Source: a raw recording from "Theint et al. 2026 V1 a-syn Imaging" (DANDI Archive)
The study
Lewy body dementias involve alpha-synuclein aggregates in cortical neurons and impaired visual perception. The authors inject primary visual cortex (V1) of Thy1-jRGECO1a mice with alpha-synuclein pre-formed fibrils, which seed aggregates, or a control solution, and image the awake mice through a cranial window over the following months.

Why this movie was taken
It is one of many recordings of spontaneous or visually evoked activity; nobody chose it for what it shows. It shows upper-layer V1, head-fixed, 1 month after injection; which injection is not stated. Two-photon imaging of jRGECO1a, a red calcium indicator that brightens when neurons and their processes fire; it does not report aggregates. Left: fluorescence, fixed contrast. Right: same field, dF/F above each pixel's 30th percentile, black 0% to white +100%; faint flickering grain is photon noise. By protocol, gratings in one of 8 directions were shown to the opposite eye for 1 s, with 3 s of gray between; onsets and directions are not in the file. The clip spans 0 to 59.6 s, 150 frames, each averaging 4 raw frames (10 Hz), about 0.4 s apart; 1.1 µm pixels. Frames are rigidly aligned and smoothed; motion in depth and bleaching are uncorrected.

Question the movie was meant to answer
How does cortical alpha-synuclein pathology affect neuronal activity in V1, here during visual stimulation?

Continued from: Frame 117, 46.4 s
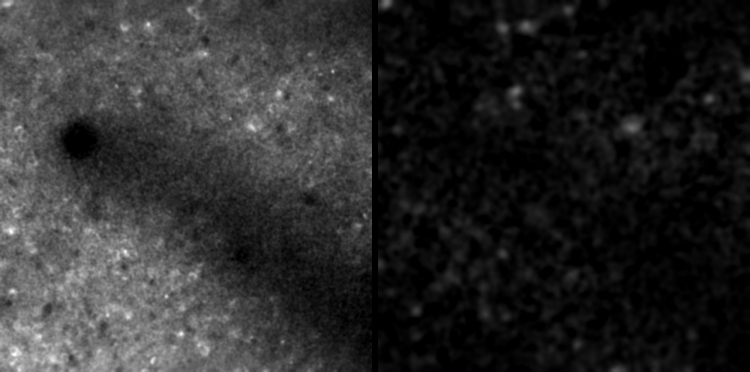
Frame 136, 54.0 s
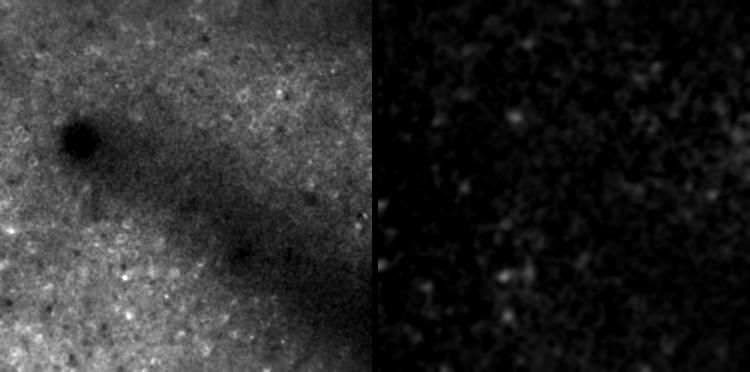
The network comes out of its subdued phase through two rounds of shared activity, each cut off as the 4 s cycle restarts. By 47.6 s the neuropil has risen, and a cell beyond the shadow that was weakly active at 46.4 s is among the brightest, as sustained drive pushing it into stronger spiking would produce. At 48.0 s the neuropil falls by about a tenth in one frame, and from 48.0 to 48.8 s the bright-resting cell fires while almost everything else is quiet. It has done so at most multiples of 4 s, so it is a grating-linked neuron.

Between 49.2 and 50.4 s single cells burst in turn: one near the upper edge, the right-edge cell, then a lower-left one. At 51.6 s the neuropil rises and an elongated source above the vessel dominates, perhaps two touching cells. One upper-edge cell is active at 47.6, 50.4 and 51.6 s, suggesting repeated recruitment late in the cycle. The neuropil drops sharply again at 52.0 s, two cycle-linked cells respond weakly by 52.4 s, and the field is at its quietest at 53.2 s, with only weak firing at 54.0 s.

The two rises therefore end, rather than begin, at the probable grating onsets.

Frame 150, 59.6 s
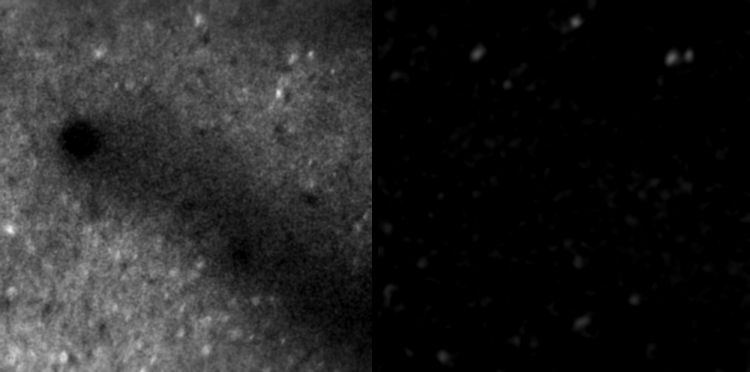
The network passes through another lull, a sparse response at the start of a 4 s cycle and one more late rise, and ends near silence. At 54.8 s the neuropil is slightly raised, but at 56.0 s it is at its floor while the left-edge cell and one below the shadow are strongly bright. The left-edge cell has fired near most multiples of 4 s, and the other is the strong cell of 0.0 s, so this is probably a grating response rather than isolated bursts. By 56.8 s only the latter leaves a weak remnant, consistent with calcium clearance.

At 57.2 to 57.6 s neuropil and scattered cells recover, led by an intense cell beside the vessel that is lost by 58.8 s. This cell and one above the vessel also fired at 41.6 s, again about 1.6 s into the cycle, as cells responding after a grating ends would. A cell beyond the shadow toward the upper edge then peaks near 59.2 s and persists at 59.6 s beside a newly active neighbour. Tissue texture is disturbed at 57.6 and 59.6 s, when sources look stretched, so the animal moves and the last dimming may be exaggerated.

The 57.6 s rise thus belongs to the late part of the cycle. Grating-locked, sparse and changing recruitment is the clearer finding; no effect of synuclein can be assigned here.

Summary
Upper-layer V1 neurons combine visual input relayed through the thalamus with local excitation, inhibition and brain state. Spiking admits calcium, which jRGECO1a reports in somata and neuropil. Here, activity was sparse and kept changing hands, but on a hidden schedule: about a third of the 120 brightest sources fired at a preferred stage of a 4.0 s cycle, where about one would be expected by chance. A few came on for roughly 1.2 s at multiples of 4 s, including the left-edge cell and the bright-resting cell above the shadow (4.4, 16.8, 28.0, 36.4, 48.0 s). Others fired about 1.2 to 2 s into the cycle, or through its later part.

Shared neuropil activity followed its own course, with its largest peaks at 4.4, 15.6 and 38.4 s. It tended to fall as the early cells came on, by 10 to 18% at 12.0, 16.0, 20.0, 36.0, 48.0 and 52.0 s. These falls did not disturb the tissue pattern, and jRGECO1a in Thy1 mice halves in 110 to 180 ms (PMC6181368), so withdrawal of drive explains them better than movement. Clear movement appeared only near 2.0 to 4.4 s and 57.6 to 59.6 s. Activity was subdued from 40 to about 46 s. Bleaching may make late neuropil look quieter than it was.

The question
The movie answers only part of it. The 4.0 s period matches the 1 s grating plus 3 s gray of the protocol. Three other grating recordings of this dataset show the same locking, and a spontaneous recording of this mouse, made 4 months later, does not. Visual drive therefore reaches this cortex one month after injection. The 1.2 s window is probably the grating and the rest gray, although onsets are not in the file. In that window fewer cells fired overall, so the response combines excitation of a few neurons with reduced activity in others; in other mice most V1 neurons were suppressed by large stimuli (PMC3661981).

Whether alpha-synuclein alters this cannot be told. Without the injection identity, aggregate maps or a control, none of it can be called normal or pathological. In somatosensory cortex nine months after striatal fibril seeding, spontaneous activity and synchrony were raised (PMC8643497); testing that here needs grating onsets, directions, locomotion and pupil records, and comparison across mice.

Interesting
1. Many neurons fire after the probable grating, in the gray interval, and do so repeatedly (a left-margin cell near 9.6, 13.6, 21.6, 29.6 and 57.2 s). They may respond to grating offset, rebound from suppression, or carry a late response like that seen in V1 for about 2 s after a grating flash (PMC4537103). Confidence in the timing is high, in the cause low. Varying grating duration, with whole-cell or interneuron recording, would separate these.

2. Two touching neurons below the vessel fire together at 15.6, 22.4 and 38.0 s, yet one fires alone at 20.4 and 22.0 s and the other at 30.0 and 35.2 s. They may share input or be connected, but are not a fixed unit. Confidence is moderate, because signal spill could contribute to the joint events. Longer neuropil-corrected traces would test the pairing; paired recording or single-cell optogenetic stimulation would test connection.

3. The bright-resting cell above the shadow is visible throughout and is one of the most reliable cycle-locked neurons, quiet outside its window. Its locking is fairly certain; its resting brightness could be raised calcium, excess indicator or autofluorescence. jRGECO1a also accumulates in lysosomes in these mice (PMC6181368). Emission spectra and post-mortem phospho-synuclein staining could distinguish these and test any link to aggregates.

